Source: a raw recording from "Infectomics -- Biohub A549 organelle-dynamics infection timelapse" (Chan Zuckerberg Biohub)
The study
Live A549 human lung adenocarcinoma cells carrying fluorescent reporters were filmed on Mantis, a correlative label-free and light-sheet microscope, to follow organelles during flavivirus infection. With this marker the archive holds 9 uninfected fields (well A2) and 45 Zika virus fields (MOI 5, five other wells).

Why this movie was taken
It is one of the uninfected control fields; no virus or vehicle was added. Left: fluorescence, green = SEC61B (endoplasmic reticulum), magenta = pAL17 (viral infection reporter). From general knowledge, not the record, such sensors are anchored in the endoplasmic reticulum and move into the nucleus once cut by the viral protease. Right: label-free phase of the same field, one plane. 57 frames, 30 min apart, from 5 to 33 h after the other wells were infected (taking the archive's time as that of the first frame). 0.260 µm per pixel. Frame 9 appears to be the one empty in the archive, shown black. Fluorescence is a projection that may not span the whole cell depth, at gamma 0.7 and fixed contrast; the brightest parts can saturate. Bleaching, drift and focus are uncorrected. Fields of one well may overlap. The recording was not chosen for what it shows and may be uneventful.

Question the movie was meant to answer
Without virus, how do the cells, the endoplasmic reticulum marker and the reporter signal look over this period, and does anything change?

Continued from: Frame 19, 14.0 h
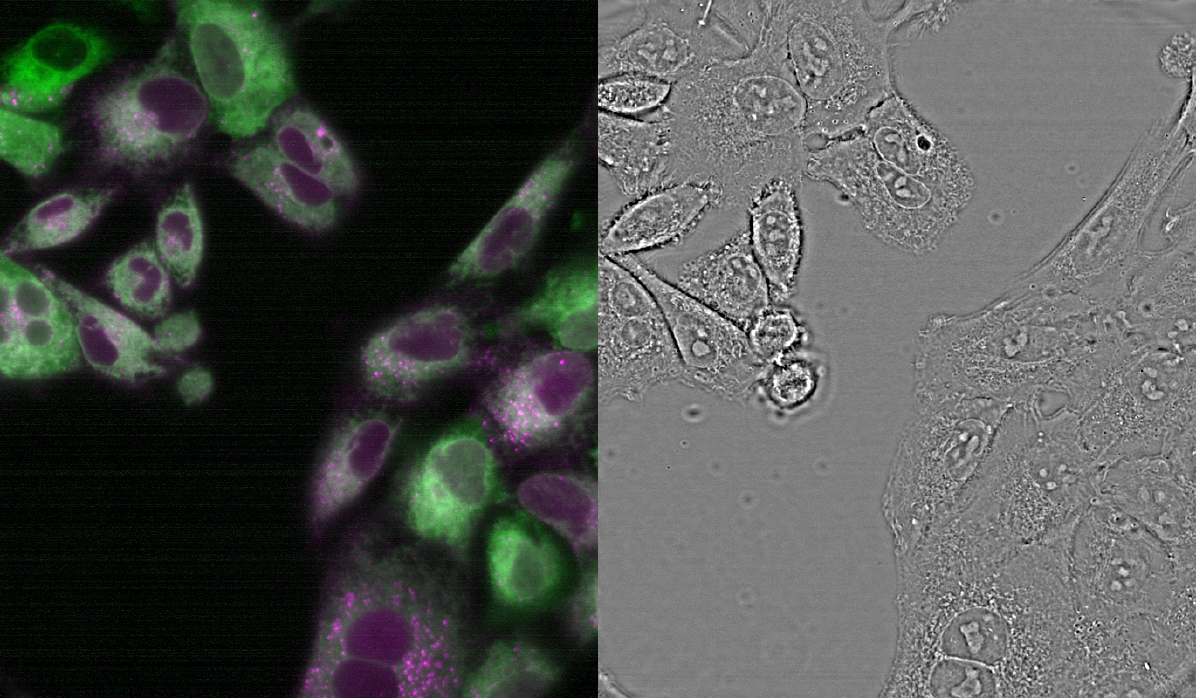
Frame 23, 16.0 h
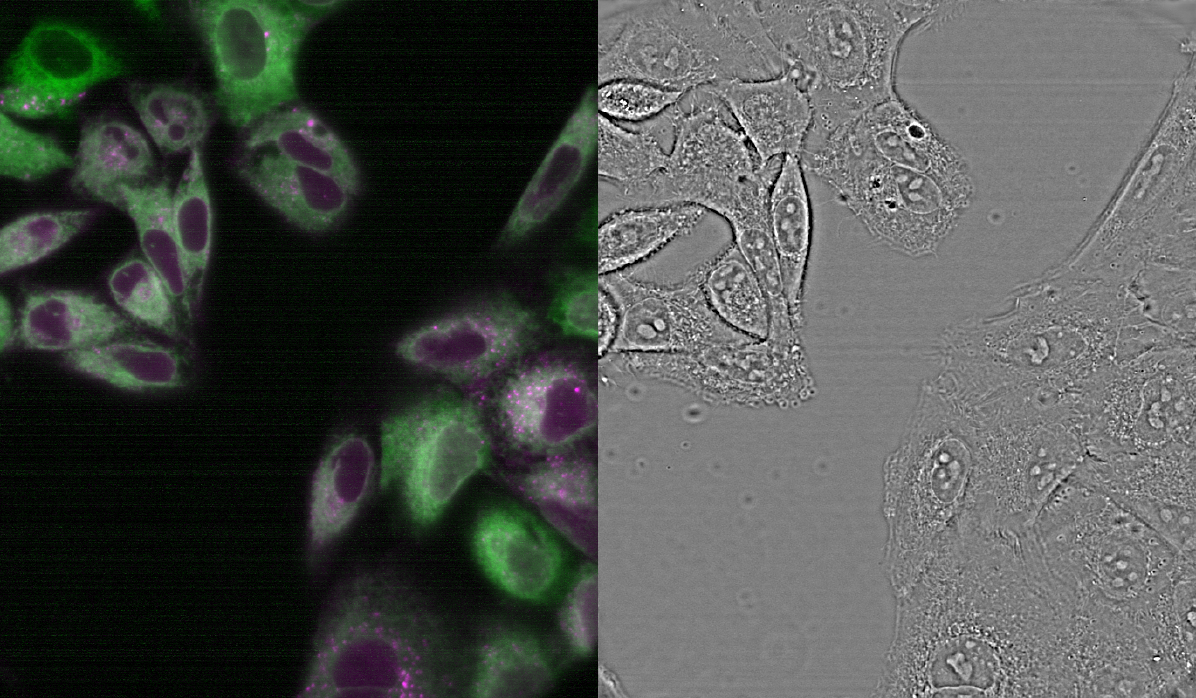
The two refractile bodies at the foot of the upper-left island were living daughters, so breakup is ruled out. By 14.5 h both have re-spread with small nuclei that already hold reporter. Those nuclei are larger but lobed at 15.0 h and mostly smooth and oval by 15.5 h. Reporter import thus returns within about 30 min, while nuclear growth and rounding take about an hour more, probably as chromatin decondenses and the envelope expands.

The large flat cell at that island's top then divides. Its nucleus is indented but reporter-filled at 15.0 h. By 15.5 h the cell has contracted and thickened, with ER and puncta around a dark centre that has lost reporter, as expected once the envelope opens. By 16.0 h two daughters lie side by side, their nuclei still small and fragmented-looking but regaining reporter.

The SEC61B-rich cell with three nuclear profiles has apparently drawn in from a flat shape at 15.0 h to a refractile sphere at the field margin from 15.5 h, probably entering mitosis. The giant cell has shifted, leaving one nucleus clearly visible; it still holds reporter, but only about a third of its 5.0 h level.

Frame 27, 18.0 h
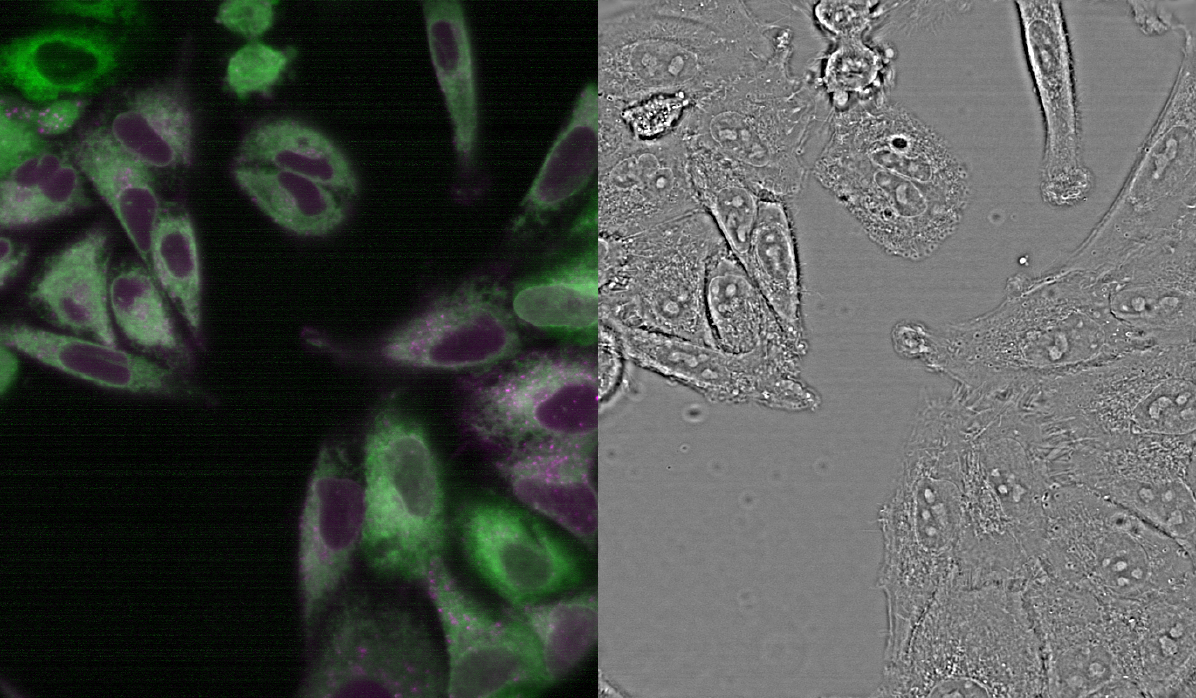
The SEC61B-rich cell on the upper edge of the gap has probably just divided, again without virus. It was flat with a smooth nucleus until 17.0 h and still showed that nucleus at 17.5 h, though it looked more granular in phase. By 18.0 h two similar refractile bodies lie end to end, joined by a narrow waist. Their blebbing suits late cytokinesis, when cortical tension is high; cell death is less likely but open until they re-spread.

The upper-left island's newest daughters have rebuilt their nuclei. Fragmented-looking at 16.0 h, these are larger and well filled with reporter by 17.0 h. One is now smooth and oval, but its sister remains lobed two hours after division, so rounding is not always quick. At the left margin, the SEC61B-rich sphere is still round, 2.5 h after it appeared. If it is the multinucleate cell in mitosis, that is far slower than its neighbours, as a spindle with too many poles might be.

A spindle-shaped cell, its nucleus also reporter-filled, has crawled into the gap behind a ruffled tip, and the right-hand island's edge cell extends a similar process. Across both islands reporter puncta have become sparse, with no matching change in cell health.

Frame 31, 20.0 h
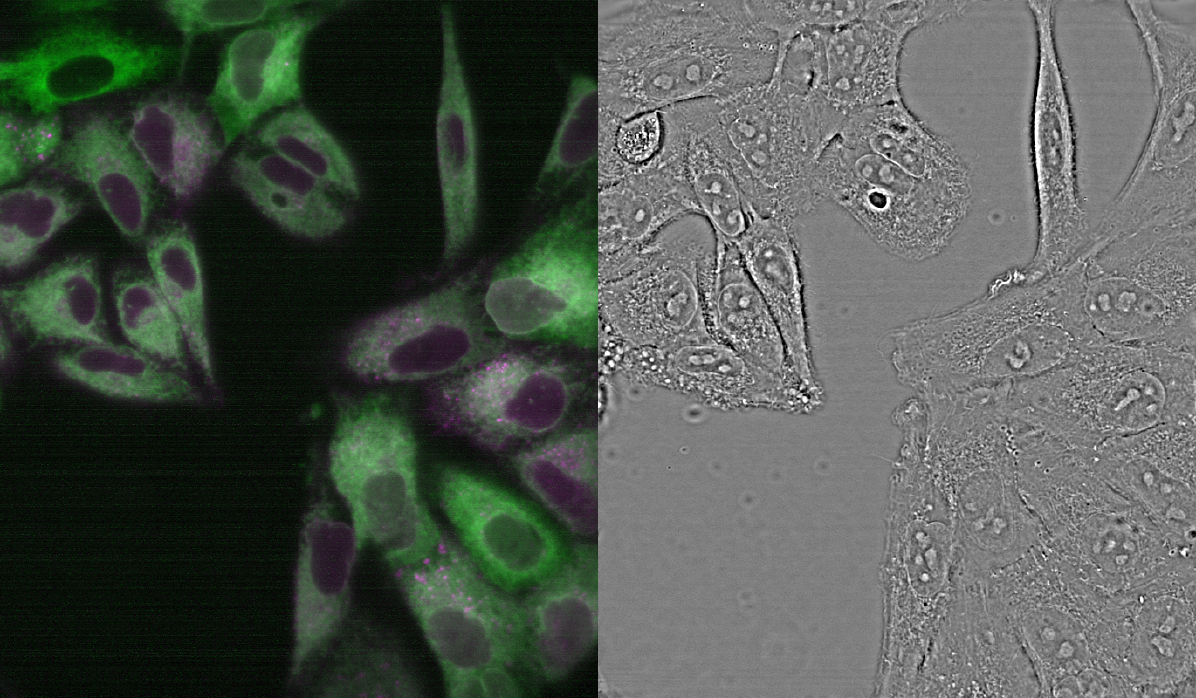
The SEC61B-rich cell did divide, so death is ruled out. Both bodies re-adhere by 18.5 h, and by 19.0 h the lower daughter is flat with a distinct, indented nucleus. Its nucleus stays reporter-poor, as its mother's apparently was, so a weak nuclear pool probably reflects low reporter expression or processing rather than unfinished import.

The vacuolated cell's two adjoining daughters now show vacuole turnover: the upper one's vacuole shrinks, while from 19.0 h a new one grows in the lower, excluding ER. Fluid uptake or endosome fusion could cause this without virus.

In the upper-left island's triangular cell, nuclear reporter fades at 18.5 h, then is distinct from 19.0 h. Its nucleus remains visible in phase, favouring masking by ER over envelope opening. The sphere at the left margin stays round to at least 19.0 h, some 3.5 h in all, then lies mostly outside the field; a stalled mitosis would fit, but its fate is not seen.

The gap-facing cell replaces its thin process with a broad lamellipodium, and the crawling spindle cell reaches the right-hand island by about 19.5 h.

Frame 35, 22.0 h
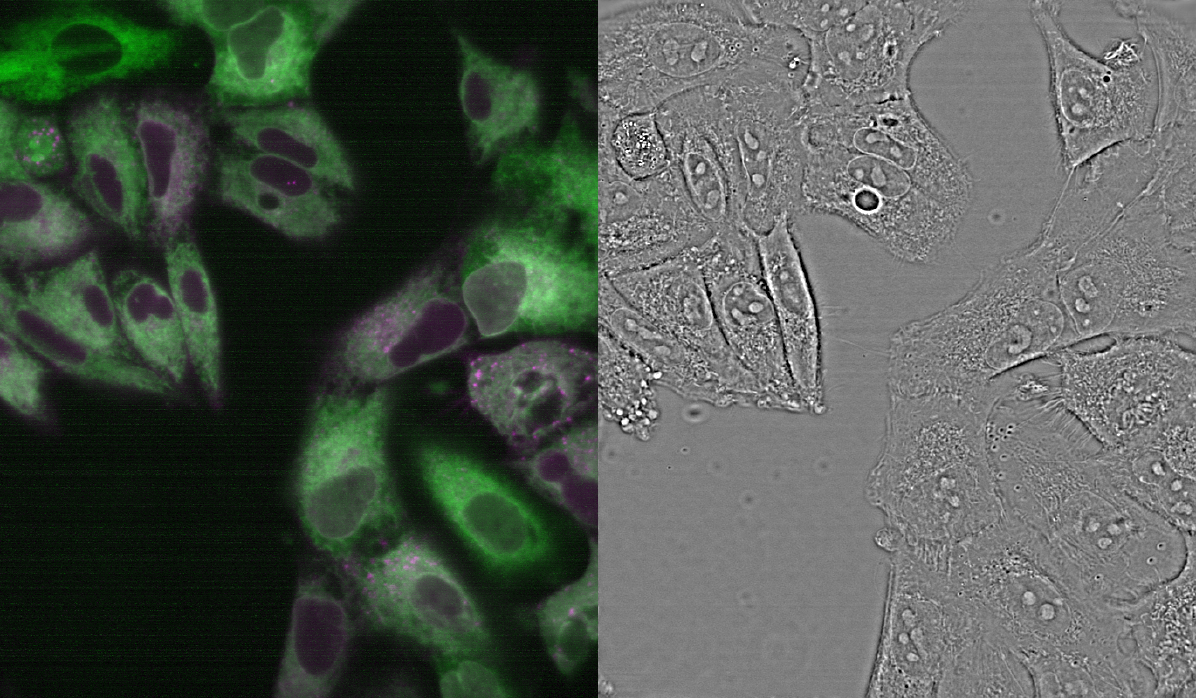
The puncta-rich cell of the right-hand island is probably entering mitosis, again without virus. Its reporter-filled nucleus persists through 21.5 h, but by 22.0 h the cell has pulled in its margin, leaving retraction fibres and a gap beside its neighbour. Reporter no longer fills a nucleus, ER is arranged around and between irregular dark patches, rod-like bodies in phase could be condensed chromosomes, and puncta lie farther out. Early envelope breakdown fits this rapid change best. A second cell, lower on that island at the field edge, contracts in the same half hour and also loses its smooth nuclear outline, so it may be entering mitosis too.

A bright reporter focus has overlain the puncta-rich cell's nucleus in most frames since about 12 h, fading briefly at 19.5 to 20.0 h, and is gone by 22.0 h. Two fainter ones now overlie a nucleus in the vacuolated pair. They could be nuclear aggregates or vesicles above or below the nucleus, which a projection cannot separate.

The crawling spindle cell shortens, then spreads a ruffled edge sideways toward its neighbour. On the gap edge, the SEC61B-rich cell moves its nucleus and body into the strip left as the elongated edge cell withdraws. The lower daughter's vacuole persists.

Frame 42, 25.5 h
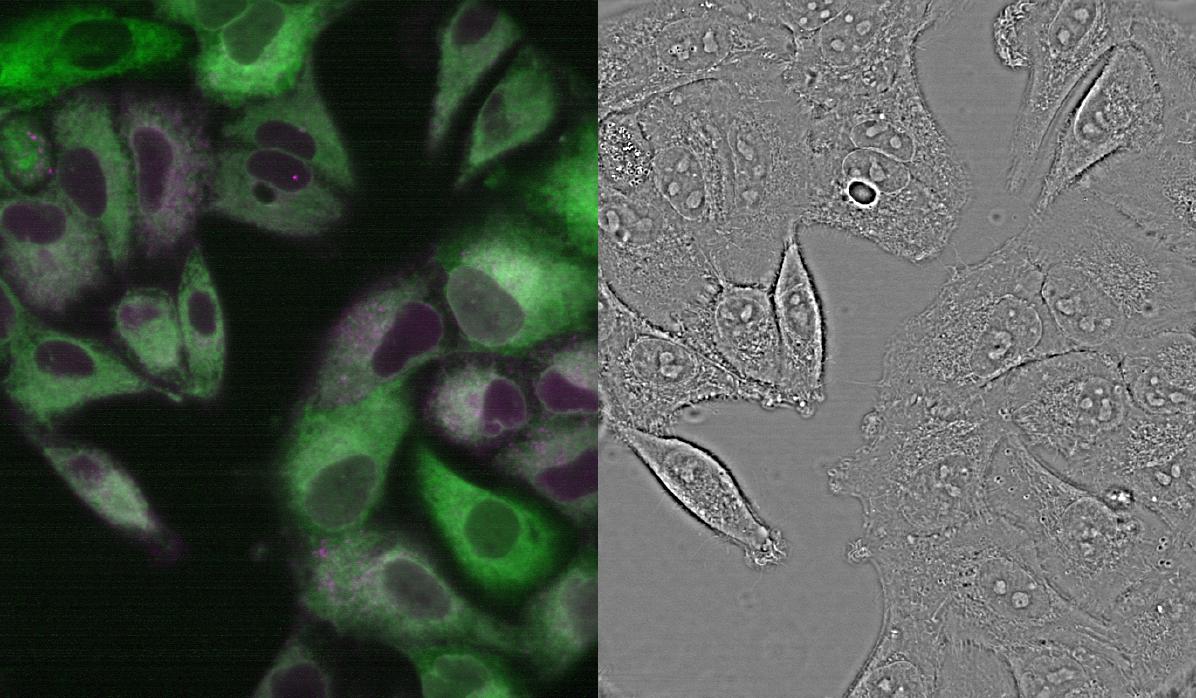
The puncta-rich cell on the right-hand island most likely divided without virus, supporting my mitotic reading. Already by 22.5 h two small cells with a gap between them stand in its place, each with a small, irregular nucleus regaining reporter. By 23.0 h both nuclei are filled and the gaps are closing. By 25.5 h both cells have flattened, and one nucleus remains cleft. The contracted cell lower on that island was also small at 22.5 h and had re-spread with a nucleus by 23.0 h, as after mitosis, with any sister outside the field.

A spindle-shaped cell has crawled out of the upper-left island into open substrate. Its blebbing, ER-poor tip leads and its nucleus trails, so here blebbing accompanies motility rather than death. Nearby, the middle cell at the island's foot contracts and its nuclear reporter dims from 24.0 h, but nucleoli remain visible in phase, favouring masking by ER.

Beyond the gap, a second spindle cell arrives behind a long process between 24.0 and 25.0 h and settles beside the first. The first cell's nuclear reporter, distinct at 24.5 h, is dim by 25.5 h, again probably masked. One focus still overlies the vacuolated pair's nucleus, suggesting a stable aggregate or a vesicle held nearby.

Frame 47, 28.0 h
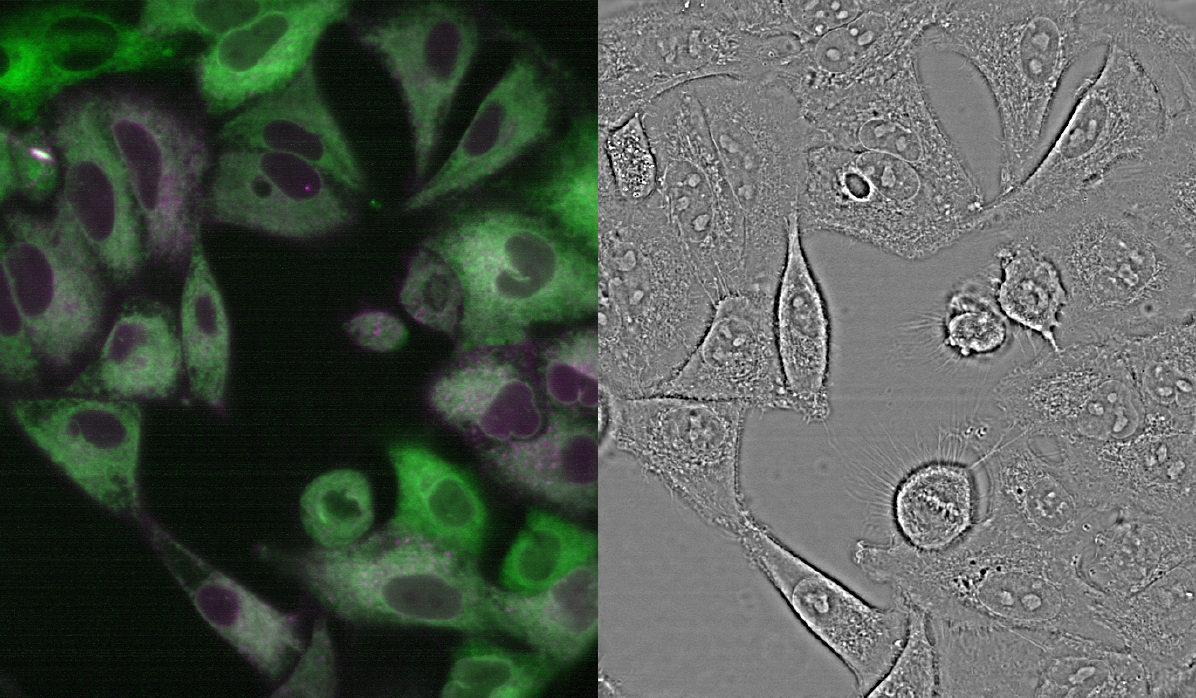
Three neighbouring cells on the right-hand island enter mitosis within about two hours, without virus. The brightest SEC61B cell has contracted by 26.0 h, with sheet-like ER around a dark centre. It is dividing at 26.5 h and has two flat daughters with nuclei by 27.0 h. The edge cell keeps its reporter-filled nucleus until 27.0 h. By 27.5 h reporter has left that space and ER strands cross it, as expected once the envelope opens, and at 28.0 h two refractile bodies carry the puncta, probably newborn daughters. The SEC61B-rich cell below indents its nucleus at 27.5 h, then rounds on radiating retraction fibres by 28.0 h, with chromosomes lined up in phase, so it is in mitosis.

The larger cell above has stayed flat with a deepening nuclear cleft since 26.5 h, so if indentation heralds division, it need not do so promptly.

Beyond the gap, both spindle cells have distinct reporter-filled nuclei from 26.5 h, as expected if ER had only masked the dim one. The crawling spindle cell reaches the lower cells, trailing a thin ER-containing process.

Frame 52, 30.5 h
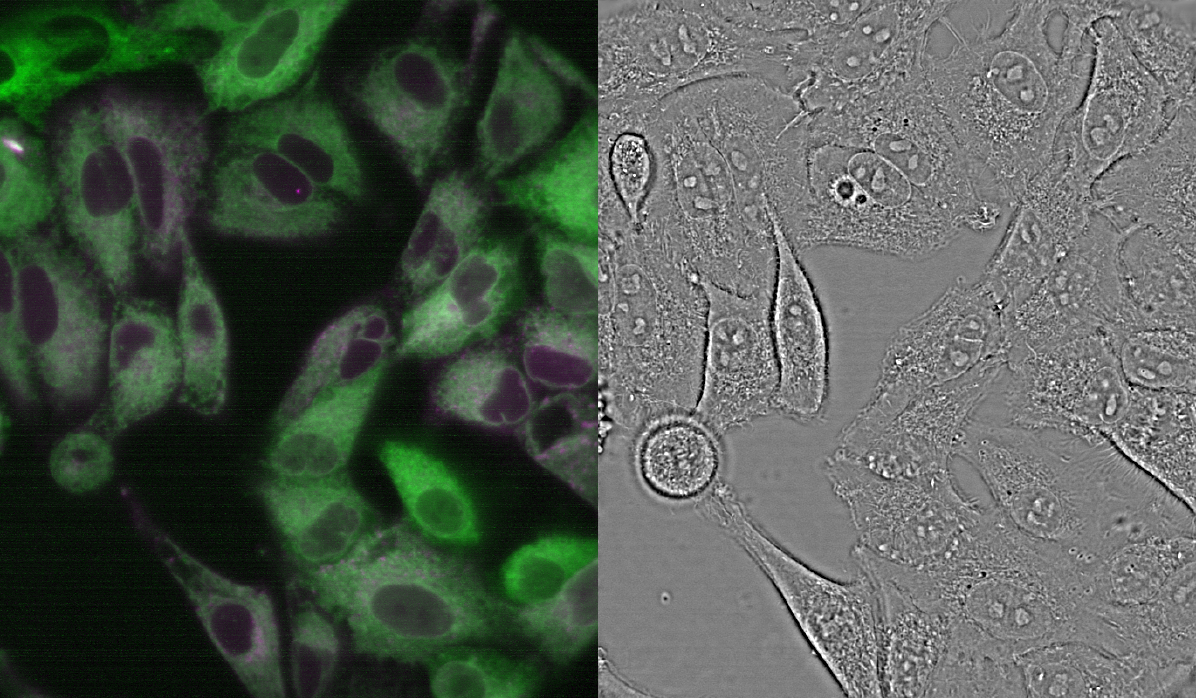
The mitotic wave continues without virus. Both edge-cell bodies are confirmed as daughters: by 28.5 h they bleb, spread and hold reporter-filled nuclei. The rounded SEC61B-rich cell, with chromosomes aligned at 28.0 h, has split by 28.5 h and re-formed nuclei by 29.0 h. The larger cell with the cleft nucleus follows, showing a chromosome plate inside an ER-lined clearing at 29.0 h and two daughters by 29.5 h. Its cleft therefore preceded mitosis by a few hours, although other nuclei stay cleft without dividing. The spreading daughters now line the gap as a nearly continuous strip. The edge cell's daughters, whose nuclei were smooth ovals at 29.0 h, have lobed nuclei by 30.5 h, so their reshaping continues after import; true fragments cannot be excluded.

Two more cells are probably in mitosis at 30.5 h: the triangular cell by the left margin has become a sphere, and a right-hand island cell has lost reporter from its nuclear area. In the vacuolated pair, the vacuole shrinks into smaller ones, while the reporter focus persists.

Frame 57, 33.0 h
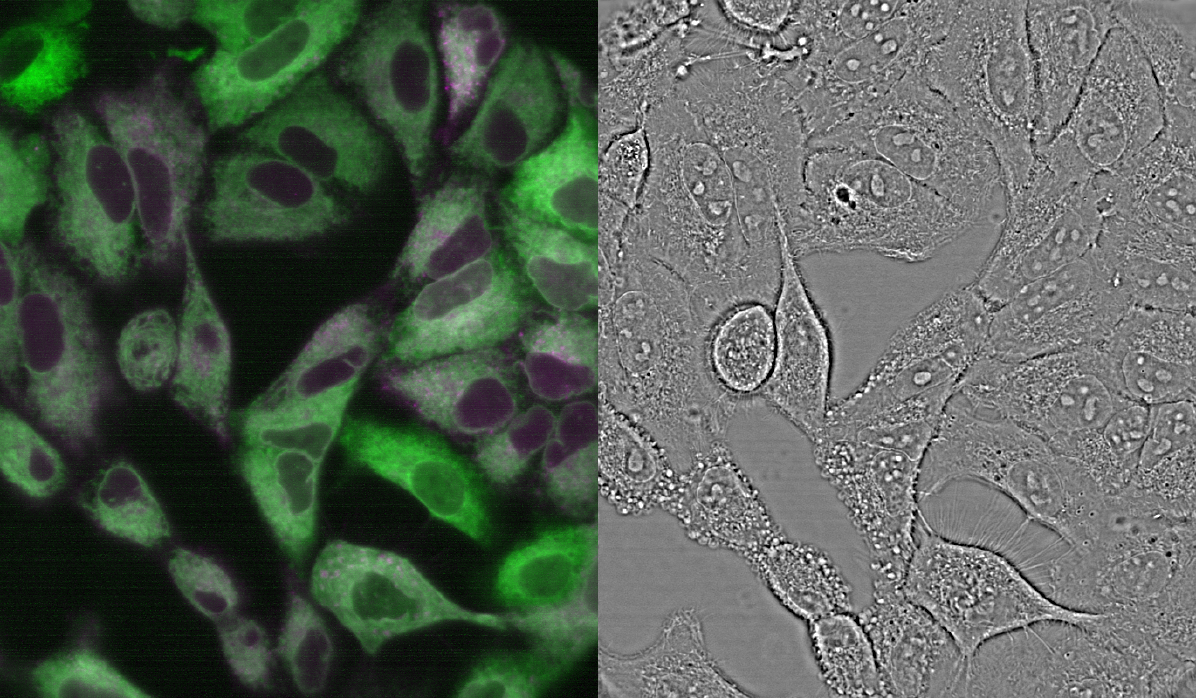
The late run of mitoses continues without virus to the end of the recording. The sphere by the left margin has split by 31.0 h, and its blebbing daughters already have re-formed nuclei, with reporter clear in one; they re-spread over the next hour. The crawling spindle cell rounds up at 31.0 h and has two daughters by 31.5 h, showing that motility gave way quickly to division. The right-hand island cell that had lost nuclear reporter resolves into two reporter-filled nuclei by 31.5 to 32.0 h, supporting mitosis.

Two more are probably entering mitosis at 33.0 h: the middle cell at the upper-left island's foot has become a refractile ovoid with no distinct nucleus, and the large flat SEC61B-positive cell has contracted on retraction fibres with an irregular nucleus.

The vacuolated pair's reporter focus fades at 32.5 h and is almost gone by 33.0 h, so it was long-lived rather than permanent, unless it left focus.

The giant cell is no longer identifiable in the field. A cell moving in from the field edge from 31.5 h carries brighter reporter and more puncta than the residents, as local bleaching would predict, though it may simply express more. Nuclear reporter, its loss and return at mitosis, and rapid ER rearrangement are thus normal background against which infected fields must be judged.

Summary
A549 cells spread, crawled and divided without virus, nearly bridging the gap between their islands by 33.0 h. Individual cells switched quickly between motility and division: a migrating spindle cell rounded at 31.0 h and had two daughters by 31.5 h.

SEC61B outlined an ER that filled the cytoplasm and joined the nuclear envelope. At mitosis it withdrew around a clearing that held the chromosomes, then rebuilt around the daughter nuclei.

The infection reporter filled many uninfected nuclei from the first frame. It left when the envelope opened and often returned within about 30 min of division (6.0, 7.0, 12.5 and 14.5 h), as expected of a soluble, imported pool. In some compact daughters it took 1.5 to 2 h to become distinct. Transient dimming with nucleoli still visible was probably masking by overlying ER.

Mitoses occurred throughout, with a late run from 26.0 h. An apparently multinucleate cell was the exception: it rounded by 15.5 h and stayed round for about 3.5 h at the field margin. Reporter puncta became sparse and nuclear reporter dimmed. In the giant cell nuclear reporter halved by 14.0 h and fell to about a third by 16.0 h, before the cell was lost from view after about 20 h.

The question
The movie answers this partly. Uninfected cells stay mostly healthy and proliferative, with an intact but variable ER, and nuclear reporter is present at 5.0 h. Cells cover 44% of the field at the start and about 80% at the end. Averaged over cell area, SEC61B signal falls by about a third by 15.5 h and then holds; reporter falls by about 60% by 22.0 h and then levels. Puncta drop about tenfold by 18 h. Bleaching is uncorrected, so I cannot call this biological. Two other control fields from the well and two infected fields also lose most puncta by 17 h, so that loss does not depend on virus. What differs in those infected fields is that nuclei become or stay bright while the ER loses reporter and gathers beside them, whereas control nuclei dim. Dim nuclear signal or ER clearing alone therefore cannot identify infection; strong, persistent nuclear signal with an emptied, condensed ER is more telling, though few fields were compared.

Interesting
1. Reporter puncta decline more obviously than SEC61B. Bleaching, dilution by growth, lysosomal clearance or falling expression could cause this. Division alone is unlikely, because the giant cell loses puncta without dividing. Cells that move in from the edge look reporter-rich (10.5 and 32.0 h), favouring some bleaching, but the plateau and the granular cell that keeps puncta to about 27 h suggest more than that. I am confident of the decline but not of its cause. Varying light dose, adding a lysosome dye and blocking lysosomal degradation would test it.

2. Nuclei often re-form lobed, and their later shapes differ: some round within an hour, others stay cleft for hours, and some lobe after first being smooth (29.0 to 30.5 h). Uneven envelope reassembly, missegregated chromosomes or cytoskeletal pressure could explain this. I am fairly sure of the shapes, less sure that lobes are connected. Chromatin and lamin labels in three dimensions would tell.

3. The vacuolated pair repeatedly grows and loses vacuoles (5.0, 14.0, 22.0 h) yet shows no later division through 33.0 h. Macropinocytosis or endosome fusion could explain the vacuoles; a link to cell-cycle delay is only a guess. Dextran uptake, PIKfyve perturbation and a cell-cycle reporter would test both.

